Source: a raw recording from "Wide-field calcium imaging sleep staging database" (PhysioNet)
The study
A collection of widefield GCaMP recordings of 12 mice at 16.81 Hz, scored by the authors in 10 s epochs as wake, NREM, REM or artefact, so that cortical calcium activity can be related to sleep state.

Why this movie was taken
It is one recording of many, and nobody chose it for what it shows. The minute was picked to hold a change of state if there was one; the authors scored all six 10 s epochs as awake. Live imaging of the whole dorsal cortex; the calcium sensor GCaMP is shown in grey as processed by the authors. Mid-grey is baseline, white +1.6% and black -1.6%, with one contrast for the whole movie; outside the brain is black. The front of the brain appears to be up. Single panel, 0 to 60 s, no stimulus stated. The 504 frames are each the mean of 2 (about 0.12 s per frame), enlarged 4-fold. Single cells are not resolved. The whole-brain mean appears to have been removed, so shared slow waves are hidden and regions can look opposed. Scale, genotype and other treatment are not stated.

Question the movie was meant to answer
How does calcium signal vary across the dorsal cortex over this minute, where and when, and does its pattern change between epochs?

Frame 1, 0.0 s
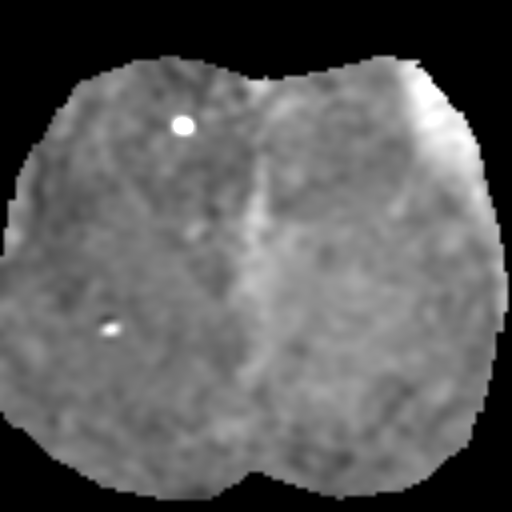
The dorsal cortex of a mouse is seen from above, with frontal and motor areas toward the front, somatosensory cortex in the middle and to the sides, visual cortex at the back, and retrosplenial cortex along the posterior midline. When neurons fire, calcium enters through voltage-gated channels and synaptic receptors, and GCaMP brightens; each pixel pools many cell bodies, dendrites and axons. Callosal fibres and shared thalamic and neuromodulatory input usually make mirror-image areas rise and fall together. In other work, wakefulness gives shifting regional patterns linked to movement and sensation, while NREM brings large slow waves. This recording asks how such patterns vary over a minute scored entirely awake. Because the whole-brain mean appears removed, brightness reports activity relative to the rest of cortex.

At this moment most of the cortex sits near baseline, with no strong matched activation of the two hemispheres. The midline strip, including retrosplenial cortex, is slightly raised, perhaps partly from the sinus beneath the skull. The frontolateral edge of the right hemisphere (if the view is not mirrored) is saturated without a counterpart opposite; local activity is possible, but its sharp border at the mask edge also suits a non-neural signal. Two compact bright spots in the left hemisphere are too small and sharp to read confidently as cortical activity.

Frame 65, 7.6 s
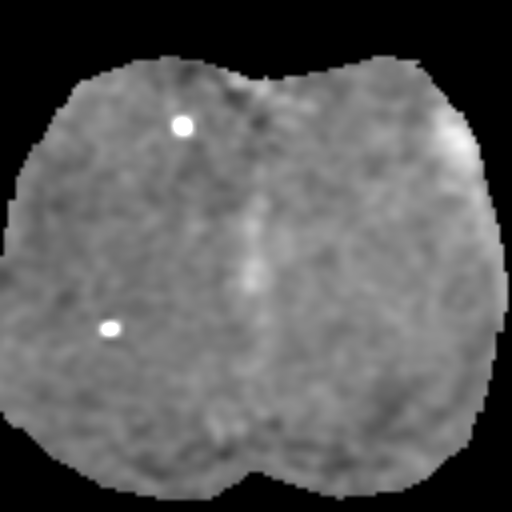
Most of the cortex stays in a low-contrast, desynchronised-looking pattern, but its frontolateral margins brighten together twice, probably as the mouse moves its mouth or face. The left margin rises to 0.5% at 3.3 s and 0.9% at 5.6 s, each time within about 0.4 s and fading over about 0.5 s, while a compact patch on the right margin brightens too. In other work, tongue and jaw sensorimotor cortex lies frontolaterally (PMC8285666), and facial movements raise calcium in sensorimotor cortex (PMC9653484). The pairing and the slower decay fit GCaMP in callosally linked orofacial areas, although both signals touch the mask edge.

The broad right-sided band seen at the start behaves differently: it fades over about 1.5 s without a left partner, so drift or stray light at the edge remains at least as likely as firing. The right patch returns alone at 7.6 s.

The midline strip stays raised near 0.5%. Such a narrow, steady band favours a contribution from the sagittal sinus over retrosplenial firing alone. The two left-hemisphere spots keep their places, which argues against neural activity. The low contrast fits the awake score but does not prove it, because removing the mean would hide a shared slow wave.

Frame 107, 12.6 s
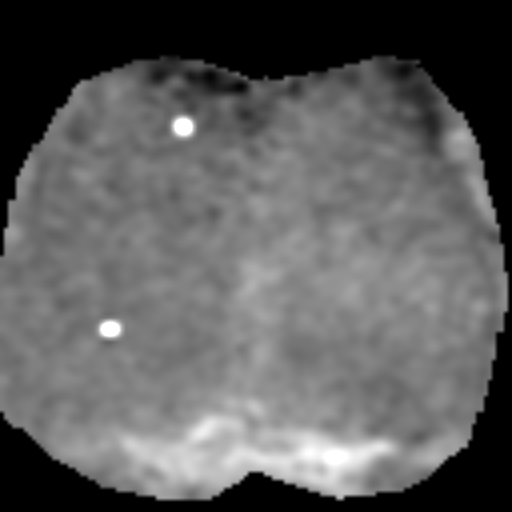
The awake mouse probably moves twice in this interval, because the posterior vessels twice flip sign within single frames. At 8.8 s they darken, at 8.9 s they brighten across both hemispheres, and by 9.1 s they are nearly back. The midline strip drops in the same step from about 0.7% to 0.1%. At 12.5 s they turn saturated dark and at 12.6 s bright, as parts of the frontal margin darken. Even the fastest GCaMP6 mouse line takes about 0.14 s to lose half its signal (PMC4177405), so firing cannot explain these reversals. In other work, body movements, chewing and licking shift the brain inside the skull (PMC12119086); displacement or altered absorption along the sinuses fits well.

The first jolt is followed by a signal that looks more neural. Both frontolateral margins brighten at 8.9 s; the left climbs until 9.5 s with a soft halo, outlasts the vessels by about a second and is gone by 10.1 s. Orofacial sensorimotor firing is plausible, though both signals still meet the edge.

Right lateral and parietal cortex stays softly raised and strengthens from about 12 s, before the second jolt, while the left side does not. The rest of the interior shows no clear change of state.

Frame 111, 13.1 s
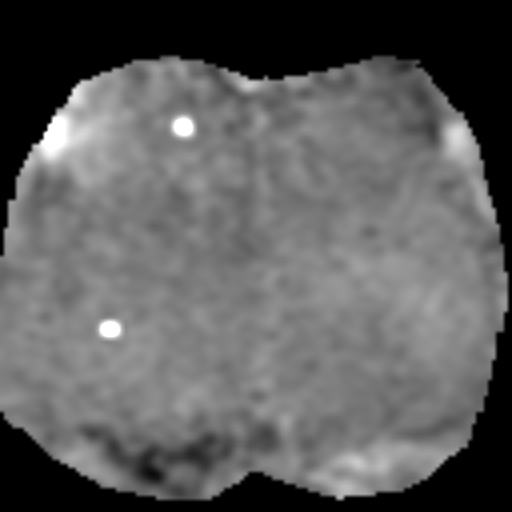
The mouse is probably in the middle of a brief movement, perhaps with real sensorimotor activity riding on it. The posterior band flips from bright to strongly dark between 12.6 and 12.8 s, nearly fades by 12.9 s, then darkens again on the left while the right side brightens. Calcium unbinding from GCaMP and its clearance take longer than such a flip, and the dark shape follows branching vessels. This strengthens the case for brain displacement or changing blood absorption over firing in visual or retrosplenial neurons.

The frontolateral margins behave differently. Both are bright by 12.8 s; the left builds to saturation by 13.1 s with a soft halo reaching into frontal cortex, while the right weakens. This paired, slower rise fits orofacial sensorimotor firing better, though edge motion is not excluded.

Right lateral cortex, probably somatosensory, brightens diffusely and peaks at 12.8 s. It was already rising before the vessels flipped and is still raised at 13.1 s, so the jolt alone does not explain it. Its breadth and duration suit neural activity, perhaps sensory firing around the start of movement, but it lacks a clear left counterpart. Nothing here indicates a change of state.

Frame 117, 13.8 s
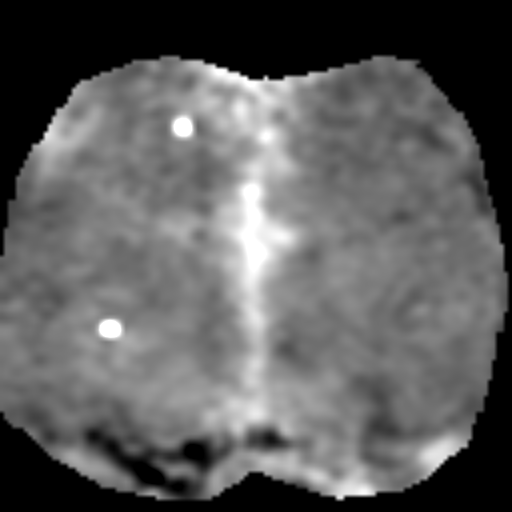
The midline cortex, or the blood in the sinus above it, now dominates. After faint flickers at 13.2 and 13.5 s, the strip surges from near baseline at 13.6 s to saturation by 13.8 s, running from the frontal margin to retrosplenial cortex. It is broadest midway along, with short lateral spurs. A rise within about 0.25 s is possible for GCaMP, and the broad part could include medial motor and trunk or hindlimb neurons recruited by body movement. But the narrow core and spurs also suit the sagittal sinus and its draining veins, where movement can alter blood absorption; probably both contribute.

The frontolateral patches stay bright until 13.7 s, then drop sharply as the midline peaks, which may mean orofacial activity giving way to trunk activity, or the brain shifting again. The posterior left vessels stay dark throughout these 0.7 s, while the right posterior edge brightens.

Right lateral cortex is still raised at 13.4 s and then falls below its surroundings by 13.8 s. Left posterior cortex, probably visual, is softly raised at 13.4 to 13.8 s without a right counterpart. These slower changes away from the sinuses could be sensory firing around the movement, though their one-sidedness leaves the reading weak.

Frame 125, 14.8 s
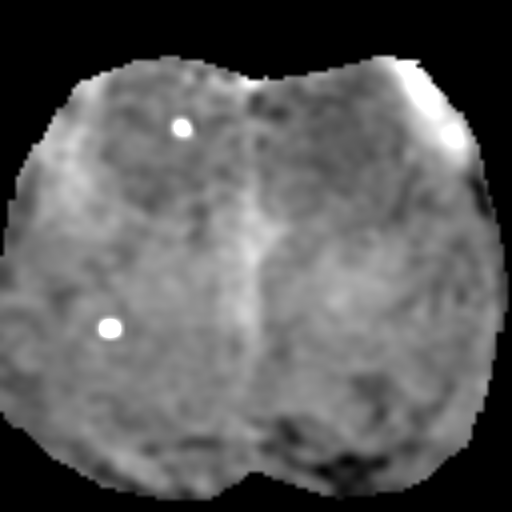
The mouse is probably still moving, with the brain shifting back and forth under the skull. The midline strip falls by half between 13.8 and 14.0 s, is saturated again from 14.1 to 14.7 s with the same core and side spurs, then almost vanishes by 14.9 s. The fastest GCaMP6 lines lose half their signal in about 0.14 s (PMC4177405), so the falls alone do not exclude firing. However, the strip's return within one frame, in step with the posterior vessels, favours displacement or altered absorption along the sagittal sinus. Those vessels lighten at 14.0 s, darken on both sides, then brighten near the sinus junction at 14.7 s.

Away from the vessels the cortex changes more smoothly. Frontal cortex dims on both sides, the right more strongly, reaching about -0.4% at 14.7 s, while a pair of soft patches forms in central cortex from about 14.1 s. Sensorimotor firing in the central areas beside relative frontal quiet is one reading; mean removal and blood volume could exaggerate the contrast.

The left frontolateral cortex brightens as a broad band from 14.3 s and outlasts the midline, perhaps as orofacial firing. The right margin saturates too but hugs the edge. Both rise while the midline is bright, which weakens my suggestion of orofacial activity giving way to trunk activity.

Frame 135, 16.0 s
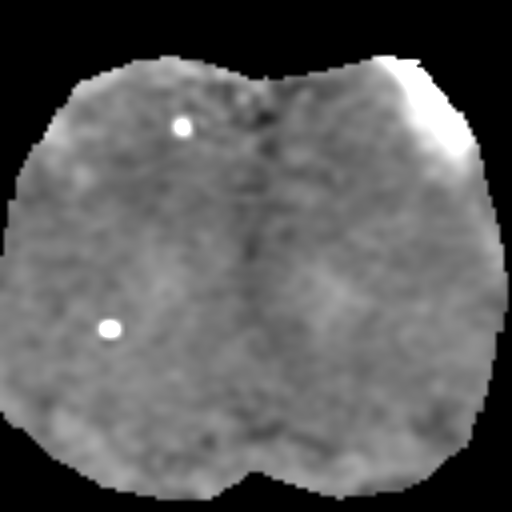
The jolt-like phase subsides, leaving a weak signal that looks more like cortical firing. The soft pair of patches on either side of the midline in central cortex, already forming before the midline collapsed, is strongest at 14.8 to 15.0 s, when the right stands about 0.5% and the left 0.3% above neighbouring cortex. Both fade smoothly and are still visible at 16.0 s. They are away from the mask edge, follow no obvious vessel and outlast the midline, so they probably reflect callosally linked hindlimb or trunk sensorimotor neurons driven by the movement or its sensory feedback. The mean removal leaves their true size uncertain.

Meanwhile the midline strip is gone by 15.0 s and becomes darker than its surroundings, and the dark posterior vessels mostly fade by 15.4 s, consistent with the brain settling and sinus absorption changing.

The left frontolateral band shrinks within about 0.2 s, which weakens my neural reading of it. A smaller marginal patch then brightens, peaks around 15.4 to 15.6 s and fades, while the right margin stays saturated over a broad band. Orofacial activity remains possible, but edge motion does too.

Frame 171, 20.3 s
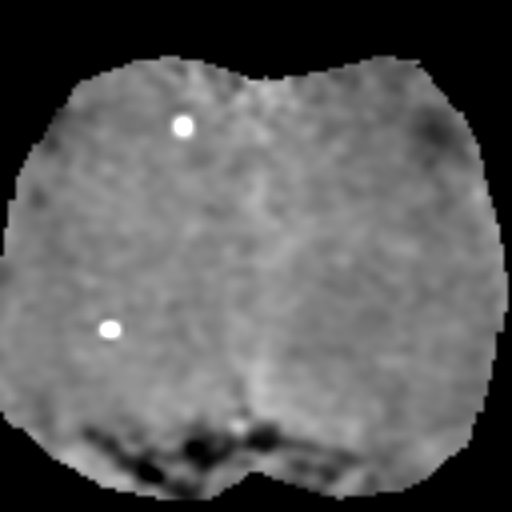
The cortex settles for about three seconds after the jolt, and then the vessels shift again. The paired central patches are almost gone by 16.7 s and lost by 17.5 s, as expected if the sensorimotor firing that probably drove them had ended and GCaMP was releasing its calcium.

The large veins change slowly and in opposite directions: the midline stays about 0.3% below baseline until 17.5 s and then recovers gradually, while the posterior edge is mildly bright at 16 to 17.5 s before darkening again. Blood volume shifting after movement could do this, as could slow settling of the brain.

The right frontolateral band breaks up and shrinks toward the margin from 16.7 s, is gone by 19.6 s, and gives way to a soft dark patch just inside the edge at 20.3 s. A single firing burst would probably clear faster, so slow edge drift or blood volume is likelier than waning orofacial activity. The left margin and left frontal cortex brighten weakly around 18 to 19.5 s, so the two sides are no longer matched.

By 20.3 s the midline turns slightly bright as the posterior vessels deepen sharply, suggesting renewed movement or altered blood absorption. The interior shows no change of state.

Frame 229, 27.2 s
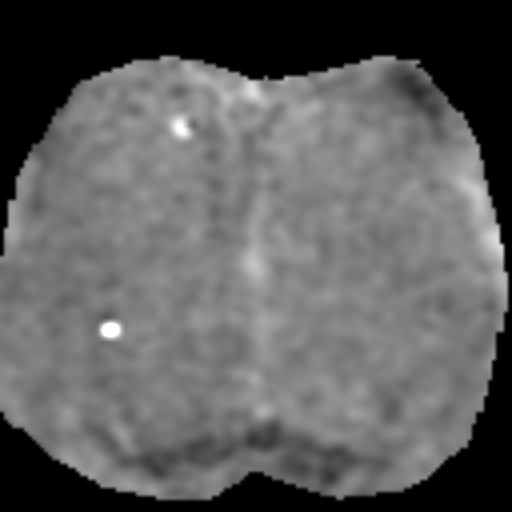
The second vessel shift finishes as another brief jolt, and the cortex then returns to a quiet, low-contrast pattern. At 20.4 s the posterior vessels flip from dark to bright, strongest right of the midline, and are dark again by 20.5 s; the midline loses its slight brightness in the same step and the right frontolateral dark patch gives way to a small bright one. Such reversals are too fast for calcium leaving GCaMP and suit brain displacement. The vessels lose most of their darkness by 21.5 s and then stay mildly dark.

The best candidate for neural firing is a soft patch in right lateral cortex, probably somatosensory. It rises from about 23.5 s, peaks near 0.3% at 24.5 to 24.9 s and largely fades by 26 s, while the matching left area stays flat. A build-up and decay over about two seconds, with the vessels quiet, fits sustained sensory firing, though a one-sided fluctuation cannot be excluded.

The right frontolateral darkening weakens at 22.5 s, returns by 24.9 s and ends nearer the front edge, which suits edge motion or changing blood volume better than sustained neuronal quiet. The midline slowly brightens again. The front left-hemisphere spot partly shrinks from 26.0 s and still looks non-neural. There is no sign of a change of state, although a shared slow wave would stay hidden.

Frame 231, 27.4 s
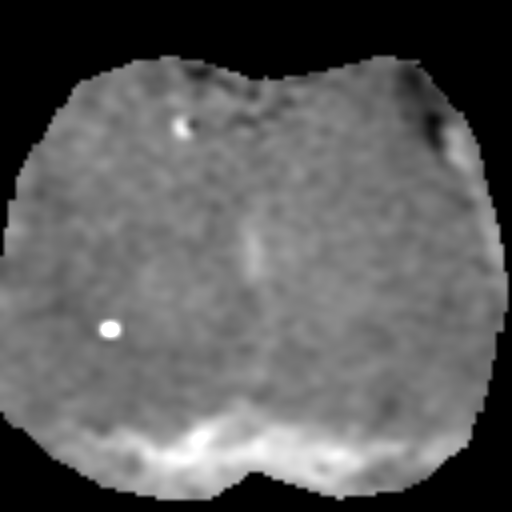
The mouse probably starts another brief movement, ending the quiet spell. The posterior vessels, mildly dark at 27.2 s, turn saturated dark on both sides at 27.3 s, then give way to a bright band by 27.4 s. GCaMP can rise within about 0.1 s, but neither calcium clearance nor firing easily explains a sharp fall followed at once by a swing of roughly 3%. Brain displacement or altered absorption around the transverse sinus fits better. The bright band is broader and smoother than the dark vessels, so some visual or retrosplenial firing could be hidden in it.

The front midline dims as the back brightens, as at 12.6 s, and the right frontolateral darkening deepens beside a new bright patch. Such a dark-bright pair suits a shifted edge better than my alternative of changing blood volume. The interior lightens slightly and then dims, opposite to the posterior band, as mean removal alone would produce. No state change is evident.

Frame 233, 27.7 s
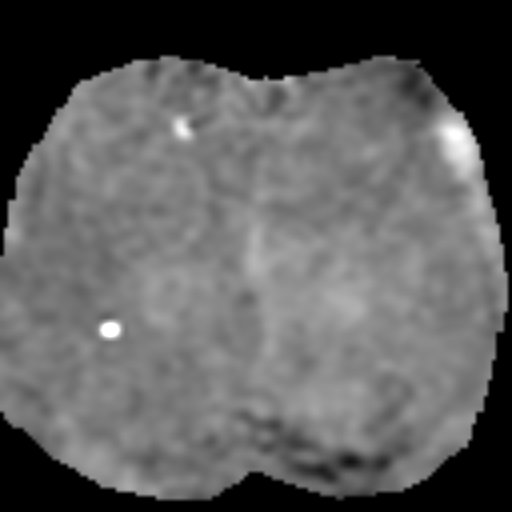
The brain is probably still rocking under the skull as the mouse moves, while central cortex may be starting to respond. The posterior band swings from bright to strongly dark between 27.4 and 27.6 s, tracing branching vessels on both sides, and by 27.7 s it has nearly cleared on the left but not on the right. Calcium leaves GCaMP too slowly for that reversal, so it weakens my suggestion that appreciable visual or retrosplenial firing was hidden in the bright band. The front midline edge brightens as the back darkens, again in opposition.

Faint, soft patches appear on either side of the midline in central cortex at 27.6 s, broader on the right. Mean removal could lift them as the back darkens, but they partly persist at 27.7 s, and a similar pair followed the earlier jolt. Weak hindlimb or trunk sensorimotor firing is therefore plausible.

The right frontolateral patch saturates by 27.6 s and stays bright, while its faint left counterpart fades by 27.7 s; orofacial firing and edge shift both remain possible.

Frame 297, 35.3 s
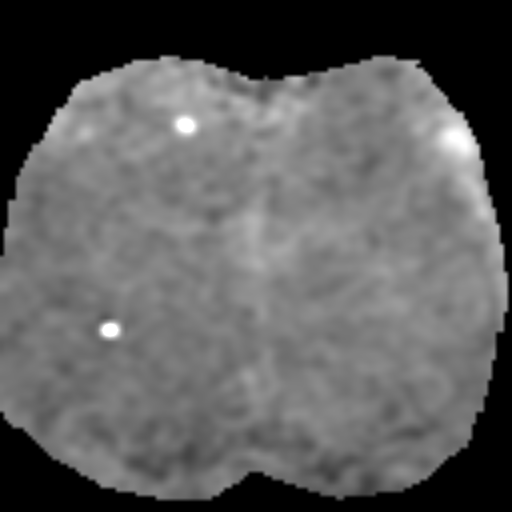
The brain settles after the jolt at 27.4 s, and its frontolateral margins respond together again. Both brighten at 27.8 to 28.0 s and fade by 28.3 s, and a weaker matched rise follows at 31.2 s without any vessel jolt. Brief paired transients lasting about half a second fit orofacial sensorimotor firing better than edge shift alone. The paired central patches are no longer distinct by about 28.3 s, so any limb or trunk response was short.

The posterior vessels, dark at first mainly on the right, are mildly dark on both sides by 29.0 s and lighten only slightly afterwards. The midline strip is brightest around 29 to 30 s. In other work, walking in awake mice is followed by a rise in cortical haemoglobin (PMC9010417), so venous absorption may contribute to these slow changes, though tissue settling could look similar.

At 33.0 s the mouse probably makes another small movement: the posterior band brightens for a single frame and falls back by 33.1 s. The right frontolateral band, already growing since about 32 s, jumps to saturation as a weaker left patch appears at 33.4 to 33.6 s. The left fades within about 0.3 s, whereas the right spreads forward and shrinks only slowly, so a brief paired response probably rides on a slower one-sided drift. The interior gives no sign of a state change.

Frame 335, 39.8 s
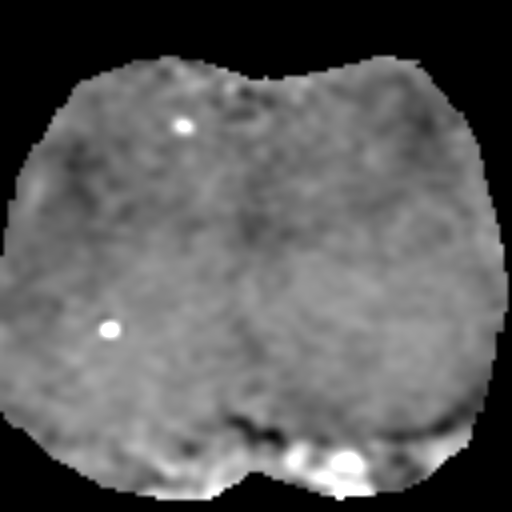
The mouse probably moves again at about 35.9 s, rests for some three seconds, and then starts a larger movement. At 35.9 s the posterior vessels turn strongly dark on both sides and recover by 36.0 s; the left darkens once more at 36.4 to 36.5 s. A fall and return within about 0.2 s suits brain displacement or altered venous absorption, not firing.

Both frontolateral margins then brighten within about 0.2 s. The left reaches 1% at 36.1 to 36.5 s with a soft halo and the right forms a compact patch; both are back near baseline by 37.0 s. As the vessels no longer share this time course, paired orofacial sensorimotor firing is the likelier reading. Right lateral cortex stays softly raised from 35.8 to 37.0 s and then dips below baseline until about 38.5 s, again without a left counterpart; some sensory firing is plausible. Medial central cortex brightens briefly at 36.0 s, more broadly than the sinus.

The new movement announces itself from 39.5 s, when the posterior edge right of the midline brightens; by 39.8 s it is saturated directly behind a thin, sharply dark line. That bright-dark pair along the transverse sinus fits a displaced vessel edge better than visual firing. The frontal half darkens softly as the central interior lightens on both sides. No state change is evident.

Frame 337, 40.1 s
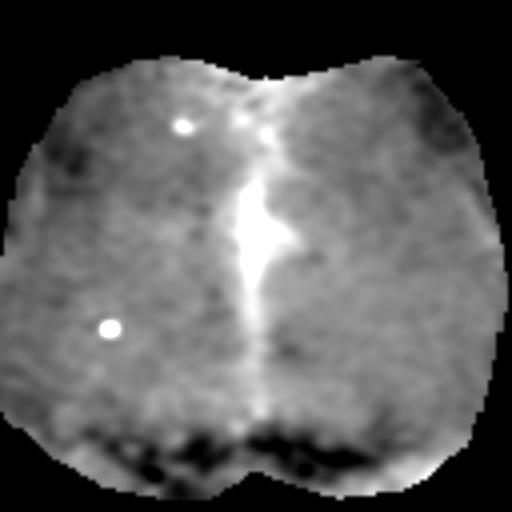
The movement that began at about 39.5 s now displaces the brain more fully, or alters blood absorption across its large veins. By 40.0 s the left posterior vessels darken and the front margin brightens, while the right posterior edge stays saturated. By 40.1 s that edge has turned strongly dark, and the midline strip has jumped from near baseline to saturation. So large a fall in about 0.1 s is too fast for GCaMP to release its calcium. The midline rise alone could include a volley of medial motor or trunk and hindlimb firing, but its narrow core and mainly right-sided spur resemble the strip seen at 13.8 to 14.7 s, which suits the sagittal sinus and a draining vein better.

Both frontolateral margins are dark, the left deepest at 40.0 s and the right at 40.1 s, whereas they brightened within a frame or two in the earlier jolts. Edge shift or relative orofacial quiet could cause this early darkening. The central interior stays softly raised on both sides, and there is no evident state change.

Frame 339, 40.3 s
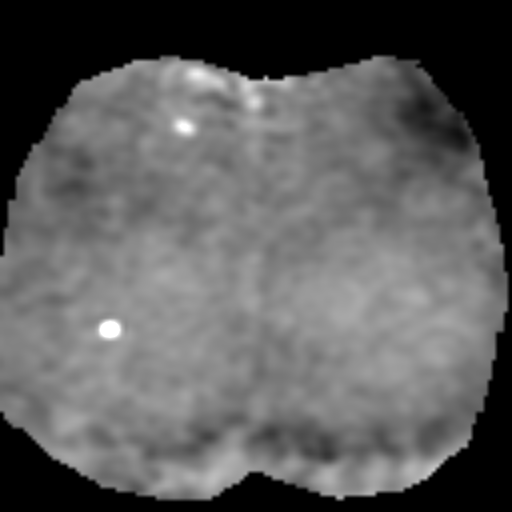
The brain rocks back and forth within two frames as the mouse probably keeps moving. The posterior vessels swing from strongly dark at 40.1 s to a bright, branching band at 40.2 s, strongest right of the midline, then to mild darkness at 40.3 s. The midline strip thins and vanishes over the same 0.2 s, from 1.5% to 0.15%. Even fast GCaMP would normally hold a longer fading tail after firing, so this loss further weakens any medial motor contribution. Displacement or altered absorption at the sagittal and transverse sinuses explains it better.

Both hemispheres remain softly bright behind the frontal areas, more broadly on the right, across what is probably somatosensory and parietal cortex. This lightening began at 39.6 s, with the first vessel change, and persists through the swings, so mean removal opposing the bright and dark vessels cannot be its whole cause. Sensory feedback or motor-related firing during the movement could drive it.

The right frontolateral darkening outlasts these reversals, so it is not simply locked to the fast jolt; relative orofacial quiet or blood volume remains possible alongside edge shift. No state change is evident.

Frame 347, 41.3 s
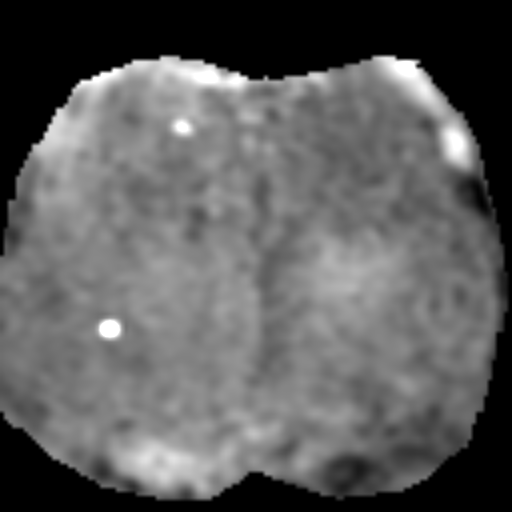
The mouse probably keeps moving while sensorimotor cortex responds. The posterior vessels turn strongly dark right of the midline at 40.4 s, are bright by 40.7 s, and split into bright left and dark right by 41.3 s. The midline strip reappears from 40.4 to 40.8 s, vanishes, returns weakly and ends beside a thin dark line, as a displaced or differently absorbing sagittal sinus would.

Central cortex is the best candidate for neural firing. Its soft brightening persists, with varying strength, through these vessel reversals and condenses by 41.2 to 41.3 s into a right patch about 0.5% above neighbouring cortex, with a left partner about half as strong. That weakens mean removal as its main cause and suggests limb or trunk sensorimotor neurons responding to movement. Right frontal cortex dims at the same time, as it did when the pair formed near 14.7 s.

Both frontolateral margins turn from dark to bright by 40.8 s and stay so. Paired orofacial firing is possible again, but the dark spot behind the right one suits some edge shift. No state change is evident.

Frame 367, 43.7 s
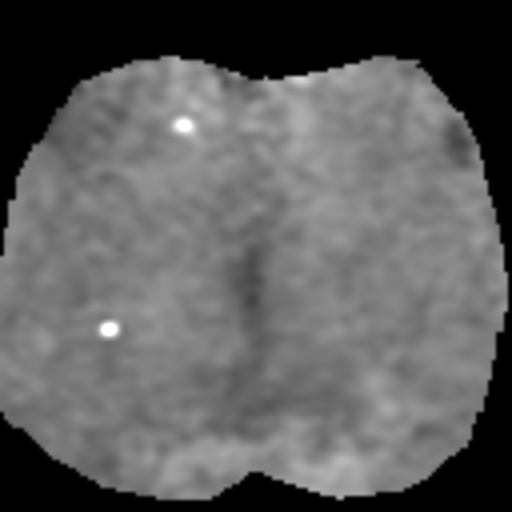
The movement that began near 39.5 s probably ends here, and the cortex settles while a sensorimotor response fades. The posterior vessels lose their strong contrast by 41.6 to 42.1 s. The right central patch outlasts them and dims smoothly, reaching its surroundings by about 43.1 s, while its left partner holds steady to 42.9 s and leaves a faint trace at 43.3 s. This slow, paired decline fits GCaMP in limb or trunk neurons whose firing is waning, as after the movement at 12.6 to 15 s.

The right frontolateral bright patch and the dark spot behind it fade together by 42.1 s, supporting edge shift over orofacial firing there. A weaker dark patch then lingers where the bright one was, so local blood volume or relative quiet may also contribute.

From 43.3 s a dark midline strip forms and deepens, spreading softly into probable retrosplenial cortex, while the posterior edge stays mildly bright on both sides, at about 0.2 to 0.3%. The same pairing followed the earlier long movement. It suits a slow change in venous blood absorption, though relative retrosplenial quiet is possible. No state change is evident.

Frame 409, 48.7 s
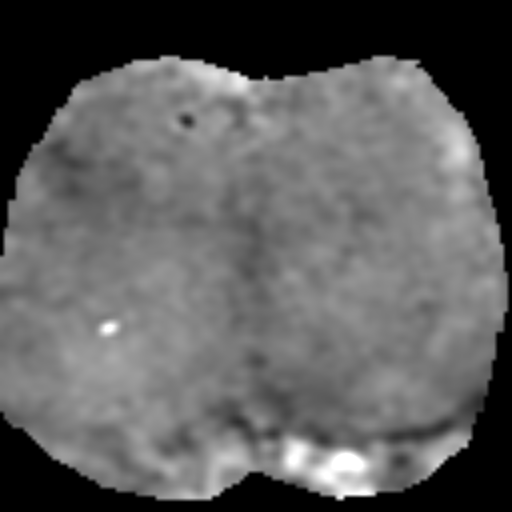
The cortex reverses its recent pattern while the mouse is probably still, and then another movement builds up. From 44 to 46 s frontal cortex brightens softly on both sides, to about 0.2%, as the right central area that was recently bright falls about 0.2% below baseline. This broad, bilateral and slow change suits relative motor cortex activity beside quiet sensorimotor cortex, or slow blood volume after the activation; mean removal makes the two hard to separate. The dark midline fades by about 46 s, as expected if sinus absorption is recovering.

The left frontolateral margin brightens first, peaking at 46.0 s, and the right band follows, peaking at 47.5 s and then shrinking. This staggered, slow course is unlike the brief paired rises after jolts. The front left-hemisphere spot flips to dark as it begins, favouring slow drift over orofacial firing.

From about 47.6 s the left posterior vessels darken, and by 48.5 to 48.7 s the right posterior edge saturates behind a thin dark line along the probable transverse sinus, as at 39.8 s. The repeated sharp pair suits vessel displacement better than visual firing. Over the same second a soft patch in left posterolateral cortex, probably visual or nearby association cortex, climbs to about 0.35% without a right counterpart, so local sensory firing is possible. No state change is evident.

